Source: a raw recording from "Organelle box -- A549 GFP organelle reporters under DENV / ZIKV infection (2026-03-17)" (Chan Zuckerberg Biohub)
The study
Live A549 human lung adenocarcinoma cells, each well carrying one GFP-tagged organelle marker (NPM1, H2BC21, ACTB, SLC3A2 or G3BP1), were imaged in 3D every 6 hours on a spinning-disk confocal in two uninfected wells, one Dengue-virus well and one Zika-virus well per marker. The collection follows the organelle reporters over time with and without infection.

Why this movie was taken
It is one uninfected control field (well A3) of the ACTB set, which has 18 control, 9 Dengue and 8 Zika fields. Left panel: GFP-tagged ACTB, a marker for the actin cytoskeleton, as a maximum projection that may not span the full cell depth; gamma 0.7, fixed contrast, brightest parts can saturate. Right panel: label-free phase reconstructed from brightfield, one plane of the same field. Scale 0.353 µm per pixel. Five frames, at 0, 6, 12, 18 and 24 h after the first frame; no virus was added to this well. Cells can move, divide or detach unseen between frames. Bleaching, drift and focus are uncorrected. Fields of one well may overlap and are not independent replicates. Nobody chose this field for what it shows; it may be uneventful.

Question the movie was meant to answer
Without virus, do the cells' number, shape, arrangement and GFP-ACTB signal change over 24 h, and if so how, as a baseline for the infected wells?

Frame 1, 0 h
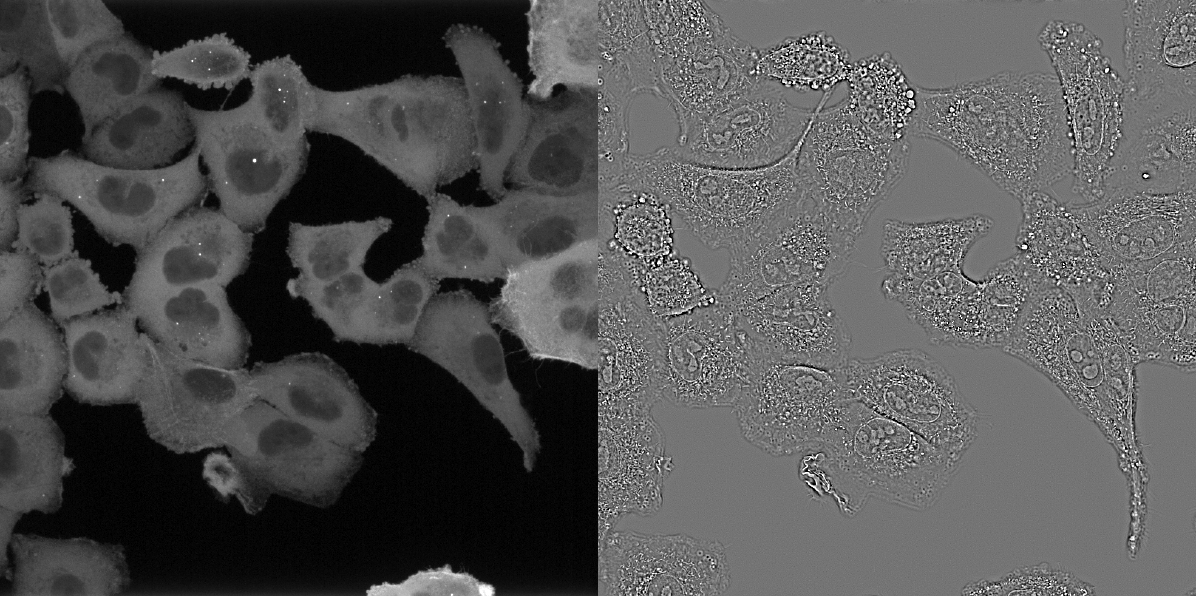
These are A549 cells, a lung epithelial cancer line that grows as adherent, motile islands. Their shape comes from actin: monomers assemble into filaments that push out lamellipodia and filopodia, while myosin pulls on the cortex and on adhesions. GFP-ACTB reports both unpolymerised and filamentous actin, so a diffuse signal cannot tell the two apart. With no virus added, the movie asks how much growth, migration and actin remodelling happen anyway, as a reference for infected wells.

At the start the culture is subconfluent: patches of touching, spread cells cover about 60% of the substrate. Actin fills the cytoplasm rather evenly and is lower in the nuclei, several of which are lobed or paired. Few thick stress fibres are resolved; fine spikes, ruffles and small beads fringe many free edges. A few much brighter cells, notably one at the right edge of the field with fine surface projections and thin fibres beyond its border, probably carry more reporter or more cortical filaments. Others appear to carry almost none: beside a tapering GFP-positive cell, phase shows a second nucleus where GFP is dark, and a tail that runs well past the GFP-positive tip, so the long tail probably belongs to this dark neighbour. A few small, compact cells are granular and ringed with round, bleb-like swellings in phase, and may be weakly attached or stressed. No cell is clearly in mitosis.

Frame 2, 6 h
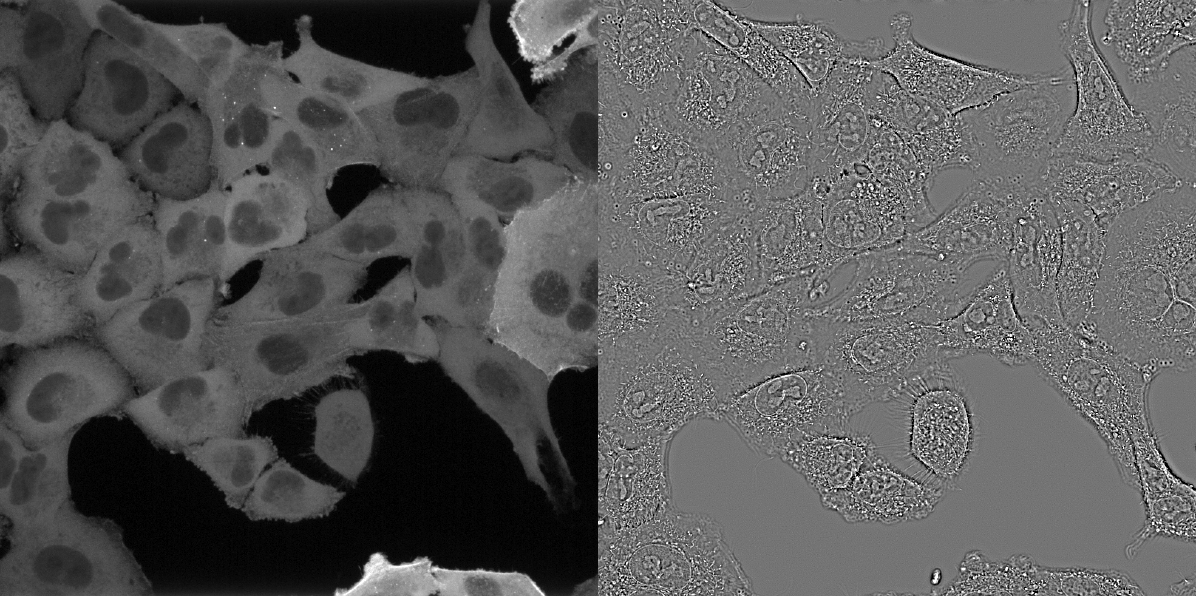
The cells have spread and moved into the open substrate, turning separate patches into a more continuous sheet; cover rises from about 60% to about 75% of the field. The large central gap is reduced to small holes, and more nuclei lie in the field. Migration into view, spreading and division could all contribute, but six-hour sampling prevents tracing most cells.

Their actin organisation has shifted too: many spiky, beaded margins have given way to smoother contacts, and fine fibres now cross some central cells. Concave edges with a thin actin rim suggest myosin tension between adhesions. The compact granular cells at the left are no longer recognisable; respreading after plating or handling stress is possible, as is departure.

Below the sheet, a compact cell trails radial fibres toward its neighbours, probably retraction fibres left as it pulled in its margin. This cell is probably entering mitosis: it has lost the sharp nuclear exclusion of actin seen in spread neighbours, keeping only a mottled centre about 15% below the periphery, and phase shows no nuclear outline, as expected once the envelope breaks down and chromosomes alone exclude actin. Retraction fibres also form when interphase cells round up after losing adhesion [PMC10165398], and a thicker cell would blur a nucleus in projection, so this is not certain. The bright cell at the right has spread yet stays brighter than its neighbours, favouring higher reporter content over a brief actin burst.

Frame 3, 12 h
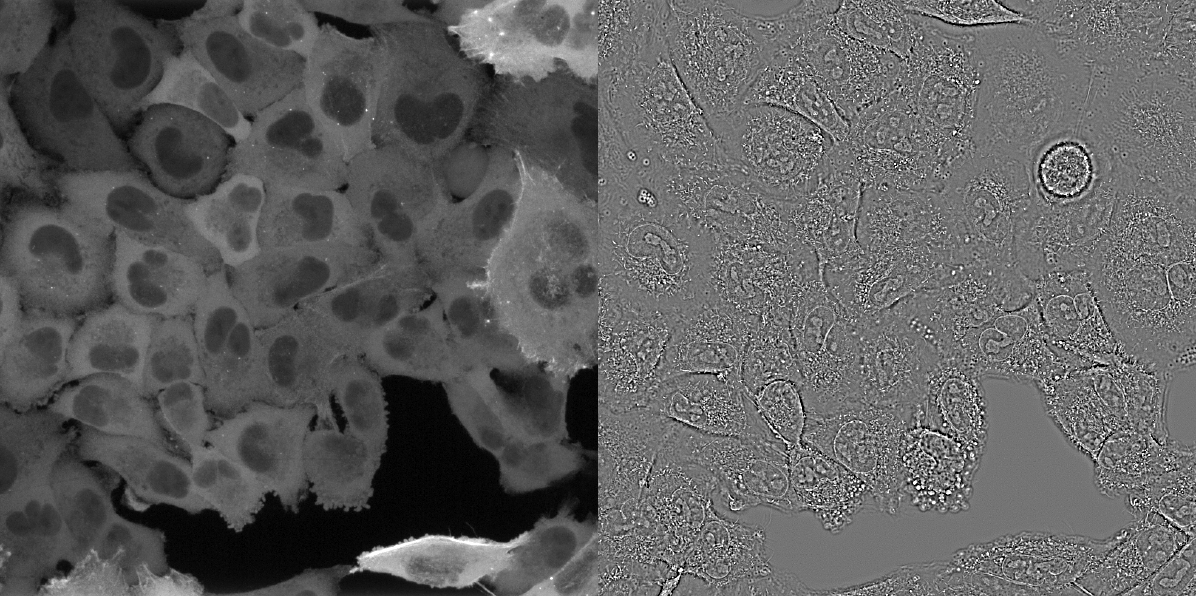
The cells have filled in their sheet and packed more tightly, now covering about 90% of the field: the three small central holes are nearly closed, the wide gap along the upper side has almost gone, the lower free edge has advanced, and more nuclei, many in smaller cells, occupy the field. Division and migration into view probably both contribute. A rounded cell in the upper right sheet, sharp in phase and without clear nuclear exclusion of GFP-ACTB, fits mitotic rounding, but no chromosomes are resolved and a loosely attached cell is possible.

Where the compact cell sat on retraction fibres, two adjoining cells now lie against the sheet. Daughters respreading after mitosis would explain this well, given that cell's mottled, unbounded centre at 6 h; reattachment beside a neighbour remains possible. Their free margins carry short, blunt projections, beaded in phase, suggesting blebbing or active cortical actin. By contrast, the cell spanning the gap's upper edge keeps a smooth, concave rim, consistent with sustained tension.

The bright cell at the right stays bright, with spikier edges and patchy surface actin, while most neighbours keep a similar diffuse signal. This is remodelling without a culture-wide reporter change.

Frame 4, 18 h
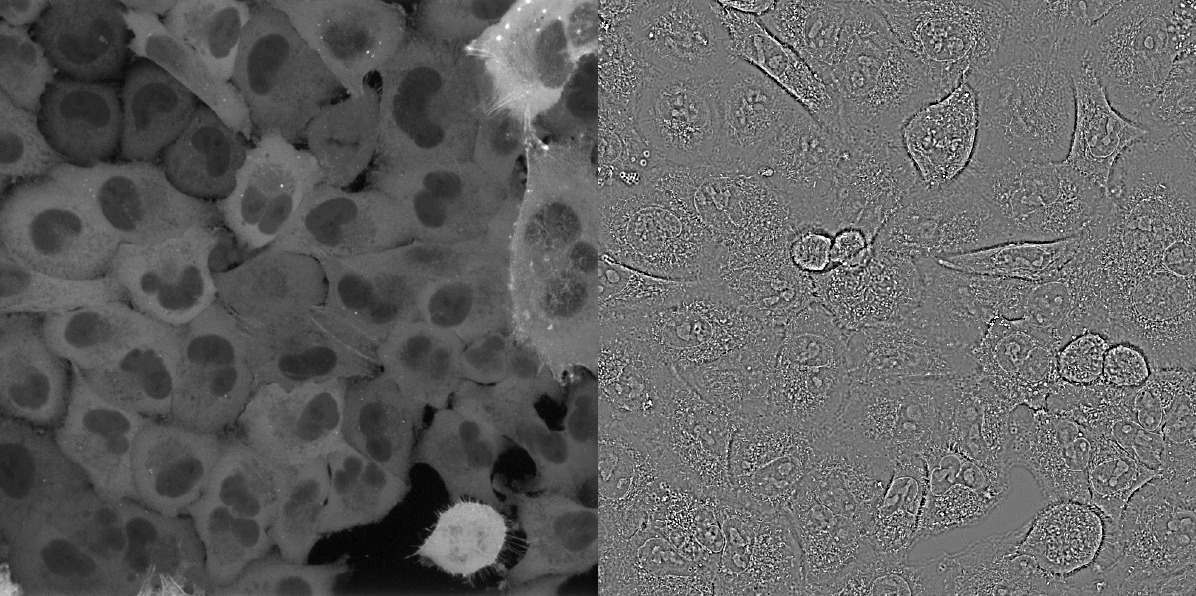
The sheet is closing its last gap. Cells have advanced from the upper margin and probably from the sides, leaving only a narrow crescent of bare substrate, less than 2% of the field. Some of what GFP shows as open is occupied: in phase, cell texture fills the lower part of the dark crescent, and a nucleus with nucleoli lies in one of the dark pores beside it, so cells with little or no reporter help to close the sheet. The blunt projections at the upper margin have given way to a smooth actin edge, so they were probably transient protrusive or blebbing activity. Thin, parallel fibres still cross a central cell, suggesting local tension within a mostly diffuse actin pool.

Proliferation is now much better supported. In the upper sheet a compact cell has lost its nuclear outline and carries a straight, actin-excluding bar about 13 µm long across its middle, most likely a metaphase plate seen edge-on. Two pairs of rounded, touching cells stand out in phase, as expected of daughters late in or just after cytokinesis, though loosely attached neighbours are possible. The earlier rounded cell is no longer recognisable; it may have divided, respread or moved.

Beside the crescent, a bright, compact cell bristles with radial actin spikes, probably retraction fibres. Several weak, blotchy dark areas replace a bounded nucleus, so it is probably in mitosis too. It may be the elongated bright cell from 12 h, but its identity is uncertain. Most other cells keep a similar signal, so crowding has not visibly shifted reporter level culture-wide.

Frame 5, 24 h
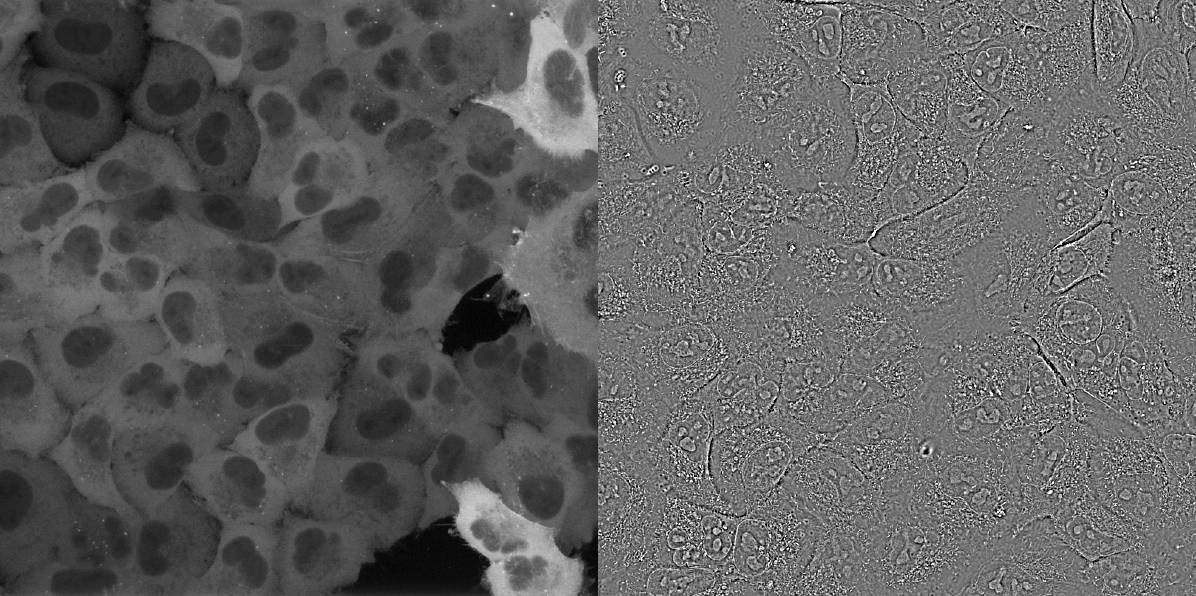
The sheet has closed: in phase, cell texture now covers essentially the whole field, so the culture is confluent. Cells have sealed the remaining bare crescent. The dark areas left in GFP are occupied by cells with little or no reporter. One, beside the bright cell at the right, contains a round nucleus with nucleoli; the other, at the lower border, contains nuclei and granular cytoplasm. The first of these lies where GFP-positive cells lay at 18 h, so neighbours have exchanged places rather than exposed substrate. Thin actin strands at the bright cell's edge suggest it or its neighbours pulled back during that exchange, so motility continues inside a closed sheet.

The spiky bright cell has given way to two adjoining spread bright cells, each with a lobed, sharply bounded nucleus and a notch between them. Division into two daughters that re-formed their nuclei and respread is the best reading, since no nucleus was bounded at 18 h; a single respread multinucleate cell or a replacement remains possible. Both rounded pairs are gone and no cell is obviously rounded. Near one pair's former place lie two dim, elongated cells, plausibly its daughters.

Fine fibres persist centrally, and bright and dim cells still coexist. Without virus, the baseline is therefore division, crowding to confluence and local rearrangement, with typical GFP-ACTB signal only slightly lower.

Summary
A549 cells spread by polymerising actin at free edges, pull with actomyosin against substrate and neighbours, and round up to divide. At 0 h they formed loose patches with spiky margins covering about 60% of the field, and a few were compact and blebbing. By 6 h (about 75%) most had joined a more continuous sheet with smoother borders and fine fibres crossing some cells; one compact cell on retraction fibres had lost its sharp nuclear exclusion of actin, probably in early mitosis. By 12 h (about 90%) two adjoining cells lay in its place, the central holes had nearly closed and the upper gap had gone. At 18 h a probable metaphase plate, two rounded pairs and a bright cell without a bounded nucleus pointed to ongoing division. By 24 h that cell had probably become two bright daughters, and the sheet was confluent in phase.

GFP alone misstates the cover: areas dark in GFP at 18 and 24 h hold cells with nuclei in phase, so the late "holes" are cells with little reporter, not bare substrate.

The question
Largely answered for this field. Without virus, cell number in view roughly doubles, from about 30 to about 60 by eye, and bare substrate falls from about 40% to essentially none, fastest between 0 and 12 h. Division contributes, but its share against immigration cannot be measured at six-hour spacing. Cells go from spiky, isolated margins to smoother contacts (0 to 6 h), then pack into often smaller shapes. GFP-ACTB stays mostly diffuse, with local spikes, rims and fibres, while a few cells remain much brighter. Typical cell signal is flat within about 4% to 18 h and some 5 to 10% below its starting value at 24 h; crowding, bleaching, focus or projection depth could explain that, so expression change is unproven. Two other uninfected fields, one from this well and one from another, also gain cover but stay less than 90% covered, so the extent of crowding depends on starting density and infected fields should be compared at similar cover.

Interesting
1. Some cells appear nearly reporter-negative from 0 h: phase shows a nucleus and a long tail beside a GFP-positive cell at 0 h, a nucleus in a GFP-dark pore at 18 h, and nuclei in both GFP-dark areas at 24 h. They may have lost, silenced or never carried the tag. I am fairly confident of the cells, less of the cause; limited projection depth or display range could contribute. Full-depth stacks, a membrane dye and phalloidin would test this.

2. Lobed or multiple nuclei are common throughout, and the large bright cell at the right contains several nuclear profiles. Failed cytokinesis, abnormal segregation or nuclear deformation could cause this. The shapes are clear, the cause is not. DNA and lamin staining, with imaging every few minutes through mitosis, would separate these; infected wells should not be credited with this phenotype without comparison.

3. Dim cells cluster at the upper left from early on, three at 6 and 12 h and four at 18 and 24 h, and two dim cells lie at 24 h near where a dim rounded pair sat at 18 h. This suggests daughters inherit reporter level. It is tentative, since lineages are untraced and similar cells may simply be neighbours. Frequent tracking, plus tag genotyping of sorted bright and dim cells, would test heritability.

